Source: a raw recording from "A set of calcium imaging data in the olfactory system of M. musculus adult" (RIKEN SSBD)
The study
The authors use in vivo two-photon calcium imaging in adult mice at several levels of the olfactory system (sensory neurons, their axon terminals in glomeruli, mitral/tufted cells) and compare activity during nasal airflow and during odors at several dilutions.

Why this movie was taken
It is one recording of a series, not chosen for its content, and may be uneventful. A living, tracheotomized mouse gets artificial sniffing (one cycle per 0.6 s, inferred) and ethyl hexanoate 1:100 (inferred from the file label) for 12 s. Onset near 55 s, so an end near 67 s, is inferred from other trials; no stimulus or breathing trace exists. GCaMP3 (brighter when calcium rises) is in mitral/tufted cells, probably dendrites in glomeruli (inferred). Both panels show the same 207 x 32 µm strip, 0.66 µm per pixel. Top: fluorescence in gray. Bottom: dF/F against the 48-53 s mean: black no change, red +30%, yellow +80%, white +150% or more, blue -25%, cyan -50%, with 4 µm blur. 263 frames, 0.106 s apart, each the mean of 3 scans, cover 48.0 to 75.8 s of an 81 s recording. Motion and bleaching are uncorrected; detector offset is not subtracted.

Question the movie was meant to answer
Does the calcium signal in this strip change around the odor period, and if so, where, when and in which direction?

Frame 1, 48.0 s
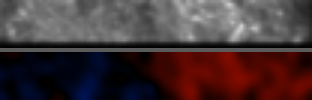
The strip most likely crosses the glomerular layer of the olfactory bulb, where mitral and tufted cells spread their apical dendritic tufts. In the mouse, sensory neurons sharing one odorant receptor converge on one or a few glomeruli per bulb and release glutamate onto these tufts; periglomerular and short-axon cells gate that input. Depolarization admits calcium, which GCaMP3 reports with a lag of tenths of a second. Airflow alone can drive the circuit, since many sensory neurons respond to mechanical pressure, so artificial sniffing gives a working baseline on which ethyl hexanoate should act at about 55 s. The odor may excite tufts or, through local inhibition, push them below baseline.

Now, before the odor, the tissue is already active and divided. One territory holds evenly labelled neuropil and sits about 2% below its resting mean. Its neighbour, across a dimmer band, contains bright short processes, probably dendrites, and its calcium signal is raised by about 11% (roughly 7-15%) throughout. So broad and sharply bordered an elevation suggests that tufts of one glomerulus, or adjacent ones, share a common input, perhaps a sniff-driven or spontaneous burst. A single frame cannot separate these, or exclude a small focus shift.

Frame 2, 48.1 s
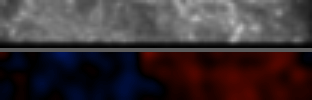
The tufts in the brighter territory lose roughly half of their calcium elevation within one frame, from about 11% to 6%, while the neighbouring glomerular neuropil stays about 2% below its resting mean. The fall spans the territory and its border persists, as expected if these dendrites share an input that is now waning, with calcium being pumped out and buffered.

Halving in 0.1 s is fast for GCaMP3, whose signal in other neurons usually takes several tenths of a second to decay. Some of the drop may therefore be a small focus shift or scan noise, and the bright processes do change slightly in appearance. If sniffing drives it, the same territory should brighten again about 0.6 s after its last peak; an isolated spontaneous burst need not. The patchy changes next door are no larger than noise.

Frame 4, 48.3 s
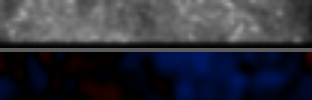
The tufts in the brighter territory have kept losing calcium: the signal passes through its resting mean at about 48.2 s and is now roughly 3-9% below it across most of the territory. The neighbouring glomerular neuropil stays near its own mean, with only noise-sized patches, so the fall is again confined to one side.

This need not mean inhibition. The reference is the 48-53 s average, so if these tufts are repeatedly active, they should dip below it between bursts as calcium is pumped out. Falling from the high at 48.0 s to this low takes about 0.3 s, half the inferred sniff cycle, which fits sniff-locked drive but is not yet a rhythm; recovery near 48.6 s would support it.

The bright dendrite-like processes hold their positions while dimming, which argues against sideways drift. A small focus shift remains possible, especially given the speed for GCaMP3.

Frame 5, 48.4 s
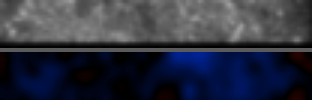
The tufts in the brighter territory have stopped losing calcium as a group. Most remain a few percent below their resting mean, about as at 48.3 s; one patch dips slightly further, while small spots at the far edge and near the border with the neighbouring glomerulus return to or just above the mean. The steep fall of the first 0.2-0.3 s has therefore flattened into a trough, as expected if calcium clearance is nearly complete and little new input is arriving. Sustained inhibition could look the same.

The neighbouring neuropil also dips, by perhaps 2-5% in one patch. That is close to its frame-to-frame flicker, so I would not call it a response, but if it spreads, the dip would no longer be confined to one side, and a focus or brightness shift would become more likely.

The prominent dendrite-like process is still in place, again arguing against sideways drift. A rise over the next two or three frames would still be needed to support sniff-locked drive.

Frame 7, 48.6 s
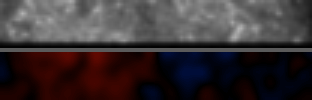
The neuropil of the neighbouring glomerulus, quiet until now, gains calcium almost throughout. It goes from about its resting mean at 48.5 s to about 5% above it at 48.6 s, with patches up to 9%, and the dim band lifts by about 3% too. The tufts across that band recover over the same frames, from 6% below their mean at 48.4 s to about 1% below it.

So the 0.6 s prediction is partly met: those tufts are recovering on time but have not regained their high. Both territories were lowest at 48.4 s and have risen since, so they differ in the size of the upswing more than in its timing. That would suit a shared sniff reaching two glomeruli with different strength from cycle to cycle, through differing receptor input and local inhibition. One cycle cannot exclude spontaneous bursts.

A rise within about 0.1 s is plausible for GCaMP3. However, small spots in the rising neuropil also look sharper, so a slight focus shift could contribute. This is before the inferred odor onset, so it belongs to the baseline.

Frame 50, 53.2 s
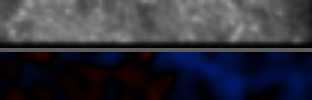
Nearly five seconds on, the mitral/tufted dendrites show no lasting change: both glomerular territories still fluctuate around their resting means, with bright processes in place and the odor not yet due.

The fluctuation is rhythmic. Calcium has kept rising and falling about every 0.60 s in both territories, in phase, by around ±5% in the brighter one and ±2% in the neighbour, which makes airflow-driven input through the artificial sniff likely. Individual sniffs differ in strength: one at 51.1 s lifted the brighter territory by about 11% and left the neighbour unchanged, so the two glomeruli do not simply copy each other. In the latest cycle both rise to about 4-6% at 52.8-52.9 s and fall after 53.0 s; the brighter territory reaches about 5% below its mean by 53.2 s while the neighbour returns to its own.

The dim band brightens slightly too, so tissue moving through focus with each sniff could contribute, although sideways movement at the sniff rate is negligible. An odor response must exceed this roughly ±10% swing or shift its average.

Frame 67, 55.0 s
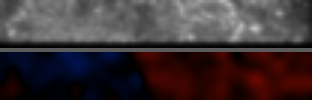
The mitral/tufted dendrites of the brighter territory gain calcium almost in unison: they lie about 7% below their resting mean at 54.9 s and about 6% above it at 55.0 s. The neighbouring glomerular neuropil instead stays about 2% below its mean, so the rise stops sharply near the dim band. That would suit a shared excitatory input to one glomerulus or group of glomeruli.

The rise coincides with the inferred odor onset, but I would not yet call it an odor response. One-sided elevations of this size or larger were present at 48.0 and 51.1 s, well before odor. It also begins about 0.3 s after a weak high at 54.7 s, just where the upstroke of the next 0.6 s sniff is due. Its 13% step is somewhat larger than the 7-9% of the strongest earlier upstrokes, which hints at extra drive.

A jump within one frame is steep for GCaMP3, and spots beside the prominent dendrite look sharper, so a focus shift may contribute. A true response should persist or build over the next sniffs.

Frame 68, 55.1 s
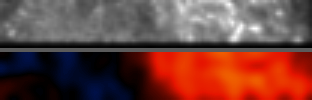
The mitral/tufted dendrites of the brighter territory are now strongly excited. Their calcium climbs in 0.1 s from about 5-10% to roughly 30-50% above the resting mean, far beyond the ±10% baseline swing. This is probably the first sniff carrying ethyl hexanoate, and the small rise at 55.0 s, which I hesitated to call odor-driven, was likely its foot.

Both the bright processes and the neuropil between them brighten in place, while the neighbouring glomerulus stays within a few percent of its mean, so a focus shift cannot easily explain the rise. The sharp limit near the dim band suits odor-sensitive sensory axons releasing glutamate onto one glomerulus or group. External tufted cells and dendritic coupling could help synchronize the tufts, though neither is visible here. The neighbour's slight, patchy dips are no evidence of lateral inhibition. Persistence over later sniffs remains to be tested.

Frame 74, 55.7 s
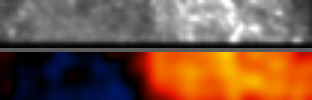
The mitral/tufted dendrites of the brighter territory stay excited and appear to follow the sniff. Their calcium peaks at roughly 50-70% above the resting mean at 55.2-55.3 s, sinks to about 30-45% by 55.5-55.6 s, then climbs back to about 50-70% at 55.7 s. The second rise comes about 0.6 s after the first, so each inhalation probably delivers a fresh odor-driven volley from sensory axons. This meets the persistence test and makes an ethyl hexanoate response much likelier, though no stimulus trace confirms it.

The trough stays far above baseline, either because GCaMP3 and calcium clearance are too slow to reset between sniffs or because the tufts remain depolarized. The second rise already nearly matches the first peak, so there is no clear adaptation yet.

The neighbouring glomerular neuropil does not join in. Its dips of a few percent become more widespread from 55.5 s, which could reflect lateral inhibition, but they remain within its baseline swing.

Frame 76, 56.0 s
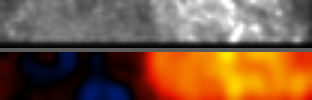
The excited mitral/tufted dendrites reach the crest of their second sniff-linked calcium rise and begin to decline. At 55.9 s the signal is roughly 55-65% above the resting mean across most of the territory and nearly 80% along the prominent dendrite-like process; by 56.0 s most of it has eased by several percent. So 55.7 s was still on the rise, and the second crest came about 0.6 s after the first, as sniff-paced input predicts. It slightly exceeds the first, probably because new calcium entry adds to what remained from the previous sniff; adaptation is still not evident.

The stronger signal along that process could mean denser input or calcium entry there, but uncorrected detector offset also makes dimmer neuropil appear less responsive.

The neighbouring glomerulus averages about 1% below its mean, a little less than at 55.7 s. That difference is within its frame-to-frame flicker, so it says nothing for or against lateral inhibition.

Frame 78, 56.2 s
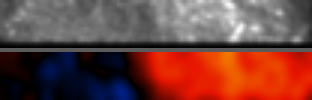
The excited mitral/tufted dendrites are now in the trough after their second odor-driven sniff response. Their calcium falls from about 50-70% above the resting mean at 56.0 s to roughly 30-50% at 56.1 s, then flattens near 30-45% by 56.2 s, with the prominent process still highest. This repeats the trough at 55.5-55.6 s, about 0.6 s later and at a similar level, as expected if glutamate input lapses between inhalations while residual calcium, indicator kinetics or lasting depolarization hold the floor up. Such an abrupt first drop is quick for GCaMP3, so a sniff-locked focus shift may exaggerate it; structures stay in place.

The neighbouring glomerulus stays about 2% below its mean. It barely changes while the responders fall by some 20 points, so it shows no sniff-locked answer of its own, either excitatory or inhibitory, that can be told from noise. Another sniff-driven rise in the responders should begin near 56.3 s.

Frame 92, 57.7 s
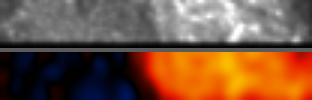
The mitral/tufted dendrites of the responding territory keep answering the odor sniff by sniff, about 2.7 s after inferred onset. Averaged over the territory, their calcium crests at about 60% above the resting mean at 56.4 s and 52-53% at 57.0 and 57.7 s, with troughs near 29% at 56.8 s and 27% at 57.3 s. The difference from 56.2 s is therefore mainly one of sniff phase. The latest crests match the first one but fall short of the 60-63% of the second and third, and the troughs are lower than the earlier 33-36%. So a slight early decline may have begun, in sensory input, its gating or the calcium carried over between volleys.

The neighbouring glomerulus still does not join in. It averages only about 1% below its mean, but the ±2% sniff rhythm that it shared with the responders before the odor can no longer be detected. It may therefore be receiving less airflow-driven glutamate, or be held down by local inhibition; this movie cannot separate these. Tissue motion with each sniff would not be expected to stop at odor onset, so it is a poor explanation for that earlier rhythm.

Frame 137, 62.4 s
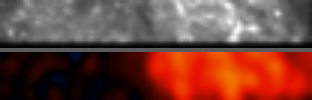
The mitral/tufted dendrites still follow the odor sniff by sniff about 7 s after inferred onset, but more weakly. Averaged over the territory, calcium crests held at 51-53% above the resting mean until 60.1 s, then fell to 43-44% from 60.6 s and to 36% at 62.4 s, while troughs sank from about 23-27% to 17%. With both phases lower over several cycles, partial adaptation is likely. Sensory neurons may be desensitizing: in mice given 30 s of odor, weakened glomerular responses were traced to the periphery [PMC4585128]. Periglomerular and short-axon cells suppressing glutamate release remain an alternative. The tissue has also shifted sideways by almost 1 µm since about 56 s and its fine structure has changed slightly, so a slow focus change may contribute.

The decline is uneven: calcium stays highest along the bright processes, at about three quarters of their early crests, while dimmer neuropil and the far edge keep about two thirds or less. Perhaps some tufts or inputs adapt faster.

The neighbouring glomerulus still does not respond and shows no detectable sniff rhythm. Its neuropil is about 2-3% above its mean by 62.3 s, so the shallow earlier depression has lifted and bleaching is an unlikely cause of the responders' decline.

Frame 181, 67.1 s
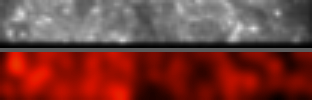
The neighbouring glomerulus, which stayed out of the odor response, is now excited. Its calcium first crept up while the odor was presumably still on, from about 2% above its mean near 64 s to 11-13% at 65.5-65.8 s, and slipped back to about 5% by 66.7 s. It then climbs steeply, from 11% at 66.9 s to about 23% (17-31%) by 67.1 s, beyond the ±10% baseline swing. The steep rise is strongest up to the dim band and coincides with the inferred odor offset. It may be an off response: rebound after inhibition, or release from lateral inhibition as the responders fall silent. The earlier creep suggests that some excitation or disinhibition began before offset. Delayed input or a flow change at valve switching would also fit. Slow tissue drift, about 1 µm by now, could feed the creep but is too gradual for the steep rise.

The original responders still crested at 32-41% through 66.7 s, so their partial adaptation has gone little further since 62.4 s. After a trough of about 13% at 67.0 s they stand at about 14% at 67.1 s; in recent cycles calcium had usually gained some 8-14 points within a frame of the trough, so the next sniff's volley already seems to be failing. A missing crest near 67.2-67.3 s would confirm that odor drive has stopped.

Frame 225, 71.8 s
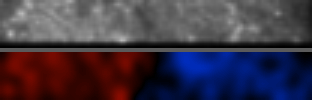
The odor drive has ended in the original responders, and the neighbouring glomerulus has given a strong response of its own. The crest the responders were due at 67.2-67.3 s never came: their calcium fell through the resting mean at about 67.4 s and has stayed about 6% below it on average, 10% at 71.8 s and nearer 20% in one patch. This undershoot could reflect lingering inhibition, after-hyperpolarization or desensitized sensory neurons answering airflow less.

The neighbour's mitral/tufted dendrites reached about 41% above their mean at 67.3 s and 44% at 68.4-68.5 s, almost as strong as the responders' late odor crests and spread evenly up to the dim band. Calcium dipped to 26-28% between these sniff-spaced crests, fell to about 23% by 69.4 s and now swings between about 10 and 20%. So fast a rise followed by decay over seconds suits an off response carried on several sniffs, through rebound or disinhibition; slow odor-driven input could also fit.

Both territories now peak in the same phase yet are offset oppositely, which suits lateral inhibition but does not prove it. Uniform bleaching cannot explain the opposite offsets, and the tissue drifts too smoothly to produce the neighbour's rise within 0.3 s.

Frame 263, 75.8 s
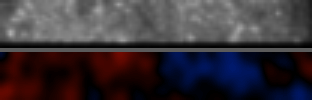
Both glomerular territories are drifting back toward their resting means but have not fully recovered almost 9 s after the inferred odor offset. The original responders' crests have climbed from about 5% below their mean near 72 s to that mean at 73.3 s and about 5% above it at 73.8-73.9 s. Their recovery is uneven, since they still sink to 9% below it at 75.4 s, reach it at the 75.7 s crest and fall again by 75.8 s. The neighbour's raised calcium has eased from 10-19% near 72.6 s to about 6% at its low and 10-12% at its crests, roughly half its level near 71 s.

Both still rise and fall together every 0.6 s, so the neighbour has regained the sniff rhythm that was undetectable early in the odor. Its return suits airflow-driven input reaching that glomerulus again.

The opposite offsets shrinking together would suit waning lateral inhibition and disinhibition, but slow tissue drift remains possible for these small residues. The strong sniff-by-sniff excitation in one territory during odor, and the neighbour's steep rise as it ended, are both far too large and fast for that.

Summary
The strip probably crosses two neighbouring glomerular territories, where mitral/tufted dendrites receive glutamate from sensory axons and local interneurons gate that input. From 48 to 55 s, calcium in both rose and fell with the inferred 0.6 s sniff, in phase, by about ±5% in one and ±2% in the other, most likely through airflow-driven input. From 55.0-55.1 s the first territory was strongly excited, reaching about 55% above rest at 55.2-55.3 s and 63% at 55.9 s. It then rose and fell with each sniff, as expected if each inhalation brings a fresh odor volley and calcium clears only partly in between. Crests held near 52% until 60.1 s, then weakened to 43% and to 32-41% by 62.4-66.7 s, suggesting partial adaptation. The next crest was missing, and calcium fell through rest at about 67.4 s to stay about 6% below it. The neighbour lost its sniff rhythm during odor. It crept up to 11-13% by 65.5-65.8 s, then rose steeply from 66.9 s to 41% at 67.3 s and 44% at 68.5 s. It decayed over seconds, to about 20% at 70-71 s and 10% by 75.7 s.

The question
Yes, in both territories, at different times. One is excited from 55.0-55.1 s for about 12 s, with sniff-paced crests (55.7, 57.7 s), ending between 66.7 and 67.4 s and followed by an undershoot (71.8 s). The other is excited as that response ends (67.1 s), peaks at about 44% and remains slightly raised at 75.8 s. Three further recordings of this field with the same odor show the same sequence: the first territory excited from 55 s and below rest after 67.4-67.6 s, the other rising from about 67 s to 34-40%. Tissue drifts sideways by just over 1 µm in this movie and similarly in the others. That is too slow for either steep rise, but could colour the gradual decline, the creep before offset and the small late offsets. With inferred odor timing and no blank trial, attribution to ethyl hexanoate, or to its removal rather than a flow change at the valve, is very likely for the first response and less certain for the second.

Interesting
1. The neighbour answers at the end of the odor, while the responders undershoot. Off responses are uncommon: about 2% of responding glomerular regions in one dye-imaging study of the mouse bulb [PMC3578271]. Rebound or release from lateral inhibition could explain it. I am confident of the event, which recurs in all four recordings, but not of its cause. Blank valve switches, varied odor durations and then blocking local GABA receptors would test it.

2. The ±2% sniff rhythm the neighbour shared before odor falls to noise early in the odor and returns afterward, while its mean dips only 1-2%. Its input may be quietly suppressed. Lateral inhibition is one explanation; reduced glutamate input is another, since in other mice suppressed mitral/tufted calcium was nearly always matched by suppressed glutamate, with little evidence for lateral inhibition [PMC8059884]. Confidence in the loss is moderate, as the same drop appears in the other three recordings. Imaging glutamate or sensory terminals alongside the dendrites would separate these.

3. The responders weaken unevenly: by 62 s bright processes keep about three quarters of their early crests, dimmer neuropil about two thirds. Some inputs may adapt faster, or less calcium may carry over between sniffs. I am fairly sure of the overall decline, which recurs in the other recordings, less of its pattern, because the plane drifts slightly. Motion-corrected imaging with a structural red marker, plus sensory terminals, would help locate the adaptation.

